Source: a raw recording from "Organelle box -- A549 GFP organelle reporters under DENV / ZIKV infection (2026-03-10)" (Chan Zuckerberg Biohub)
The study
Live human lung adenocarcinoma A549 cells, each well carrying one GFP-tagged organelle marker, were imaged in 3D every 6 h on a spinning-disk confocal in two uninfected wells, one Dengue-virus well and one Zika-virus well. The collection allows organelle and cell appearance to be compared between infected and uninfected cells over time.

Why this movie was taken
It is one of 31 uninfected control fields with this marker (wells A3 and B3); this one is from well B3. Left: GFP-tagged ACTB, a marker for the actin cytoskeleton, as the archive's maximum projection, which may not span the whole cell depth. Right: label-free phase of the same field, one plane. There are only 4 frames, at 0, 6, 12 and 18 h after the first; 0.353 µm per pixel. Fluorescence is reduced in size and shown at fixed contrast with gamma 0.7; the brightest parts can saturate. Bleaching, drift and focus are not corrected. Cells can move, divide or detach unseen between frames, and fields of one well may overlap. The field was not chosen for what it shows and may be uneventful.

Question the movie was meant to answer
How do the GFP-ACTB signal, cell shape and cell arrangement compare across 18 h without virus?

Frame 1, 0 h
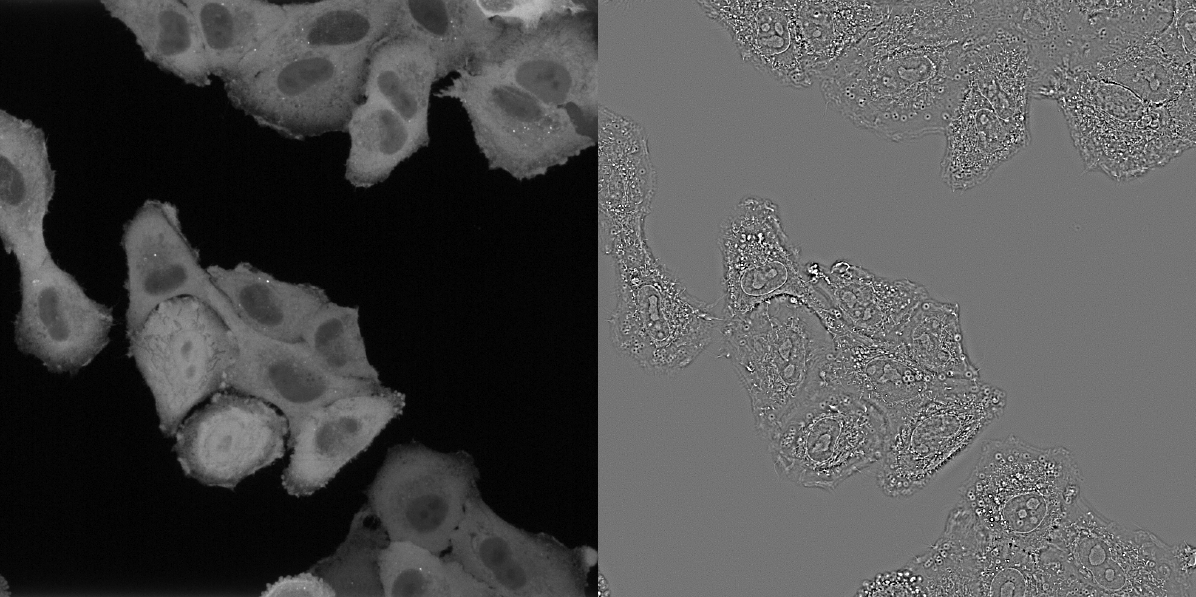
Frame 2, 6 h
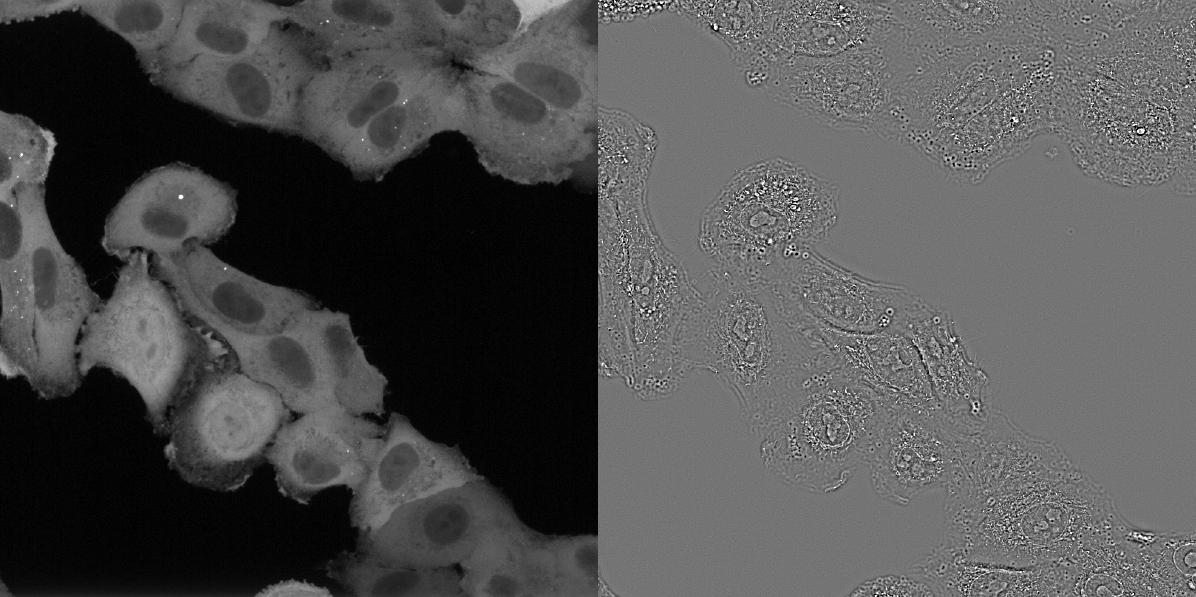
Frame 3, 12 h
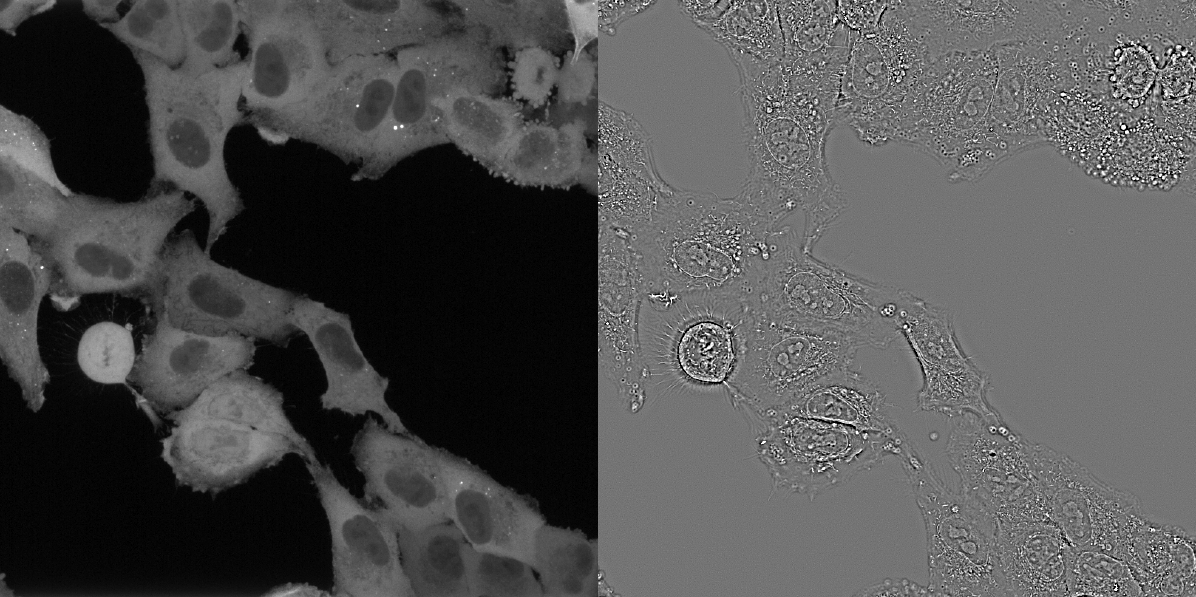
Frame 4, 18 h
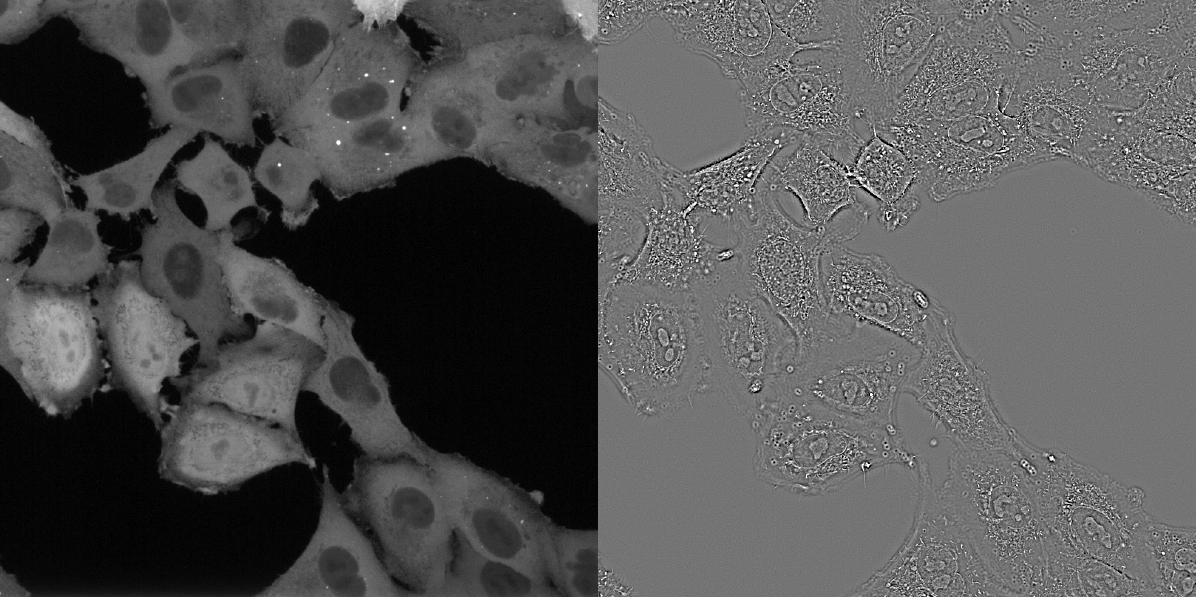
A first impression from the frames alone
GFP-filled nuclei behave as an inherited trait, passing through mitosis in a small clone. Frames: two cells at 0 and 6 h have nuclei about as bright as the cytoplasm, with dark nucleoli. At 18 h there are four such cells clustered at the same free edge, two of them where the metaphase cell stood, while most neighbours keep dim nuclei. Knowledge: actin is normally kept low in the nucleus by export, and the nuclear envelope breaks down in mitosis, so the pattern must be set up again in each daughter. Inference: a stable difference within the clone, such as cleaved or truncated GFP, a different tag insertion, or altered actin import or export. No nuclear filaments or rods are visible, which argues against nuclear actin bundling at this resolution. A marker line containing such a clone would bias any nuclear-actin readout in infected wells.

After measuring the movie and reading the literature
A small cell group with GFP-filled nuclei
In one uninfected field, two neighbouring lung cancer cells whose nuclei are about as bright with GFP-actin as their cytoplasm are followed 18 h later by four adjacent cells with the same look, probably their daughters, while every other sampled cell has a dim nucleus; an abnormal tag in a small sub-clone is the likeliest but untested cause.

What cannot be tested here comes first: lineage, because frames are 6 h apart; true nuclear concentration, because only a maximum projection is given; and molecular cause, because there is no blot, sequence or photobleaching.

GFP-actin is normally kept low in the nucleus, and adding GFP is reported not to change this (citing Dopie et al.). Most cells here obey: 42 measurements outside the group in the main field gave nuclear/perinuclear ratios of 0.36-0.77, and 104 in five other fields gave 0.34-0.84.

One group does not: 10 of 10 interphase measurements gave 0.94-1.55. It is two adjacent cells at 0 and 6 h, a pair at 12 h and four adjacent cells at 18 h. Ring placement matters. Against the brightest nearby cytoplasm the ratios are 0.80-1.04, compared with 0.47-0.63 in six controls. The nuclei are thus about equal to the cytoplasm, not enriched, but still clearly separate. Dim and bright nuclei share frames and few pixels saturate, so focus, bleaching and scaling do not explain it. The projection can shift a ratio but hardly the difference between neighbours.

Inheritance is likely, not proven. Positions, the count 2-3-4 and tight grouping at 18 h (0.66% of random sets as tight, post hoc) favour two parents giving four daughters. Four things weaken this. The metaphase cell has no nucleus to score, and its brightness (0.48) is matched by a mitotic cell elsewhere (0.54). Projected signal is not conserved across the supposed divisions, though such a sum is a poor measure. One 18 h cell touches the field edge and could have entered. And only one group was found in six movies. A post-mitotic state is unlikely: parents were bright at 0 and 6 h, one pair at 12 and 18 h, and nuclei near former mitoses elsewhere were mostly 0.58-0.82, with one at 0.91.

The likeliest cause is dull: free, truncated or mis-tagged GFP in a sub-clone. High expression alone is not enough, since brighter cells keep 0.34-0.66. The signal is smooth, shows organelles in negative and forms no bars. Against a purely free GFP, retraction fibres are labelled as in one control, in a weak test. Altered transport, as after RASSF1A loss, is not excluded.

The record is silent on tagging, and no paper was found. Mislocalised knock-in clones are known: 10-55% of sorted lines were correct in the nearest opened paper. What is left as new is one example in this line, apparently lasting through division. Its use is as a warning to check for such cells before comparing nuclear actin between wells.

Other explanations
1. Altered actin import or export with intact GFP-actin: about 12%. For: RASSF1A loss raises nuclear actin (PMC6694222). Against: no bars seen. Not excluded; no test here separates it.
2. Actin variant or partial fusion that cannot polymerise: a form of mis-tagging, not separable.
3. No inheritance; bright cells moved in or switched: about 15%. For: 6 h gaps, cells move, and A1 at 18 h lies against the left field edge, so entry from outside cannot be excluded. Dim cells sit among the bright ones at 12 h and could be mis-tracked. Against: matching positions and the 2-3-4 count.
4. Cell-cycle or post-mitotic state: about 5%. Against: bright at both 0 and 6 h before division, and pair still bright at 18 h. Nuclei near former mitoses elsewhere mostly 0.58-0.82, but one small cell was 0.91, inside neither group's usual range, and one 1.37 reading looks like a misplaced ellipse.
5. Stress or leaky nuclear envelope: about 5%. Cells look spread and healthy in phase.
6. Projection artefact: under 5% for the group difference, though it can change the exact ratio. Flat and thick neighbours alike keep dim nuclei, and nucleoli are resolved inside the bright nuclei.

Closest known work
Nearest, opened: PMC4402611, CRISPR tagging of HMGA1, VIM and ZYX in U2OS; only 10-55% of sorted fluorescent clonal lines showed correct localisation. Same: edited fluorescent clones can be mislocalised. Differs: other genes and cells, no ACTB, no following through division. Left as new: one example in an ACTB A549 line, apparently kept through two divisions.
PMC10226222 (opened): imprecise and off-target donor integration in RPE1 and HCT116. Same: a source of abnormal tags. Differs: no ACTB or nuclear filling in passages read.
PMC6694222 (opened): RASSF1A loss impairs exportin-6 export and raises nuclear actin. Differs: knockdown and cancer-line comparison, not a group inside a reporter line.
PMC9437273 (opened): cites Dopie et al. that adding GFP leaves actin's uneven nucleus/cytosol distribution. Differs: Drosophila, no clones.
PMC12485787, PMC11037917, PMC5575300: search results only, not opened.

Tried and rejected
- Expression level as cause: rejected.
- Metaphase brightness as a clone marker: weakened by a 0.54 mitotic cell in other4.
- N/C well above 1 as nuclear enrichment: withdrawn, ring-dependent.
- Integrated signal as lineage test: not conserved, uninformative in a maximum projection.
- Retraction-fibre test: inconclusive.
- A check used a doubled y offset; discarded for a check.
- 1.37 in other3 frame 2: ellipse judged misplaced, nuclei dim by eye.
- My earlier statement that no bright cell could have entered from the edge: withdrawn.
- A guessed paper id was unrelated; the last search was refused.

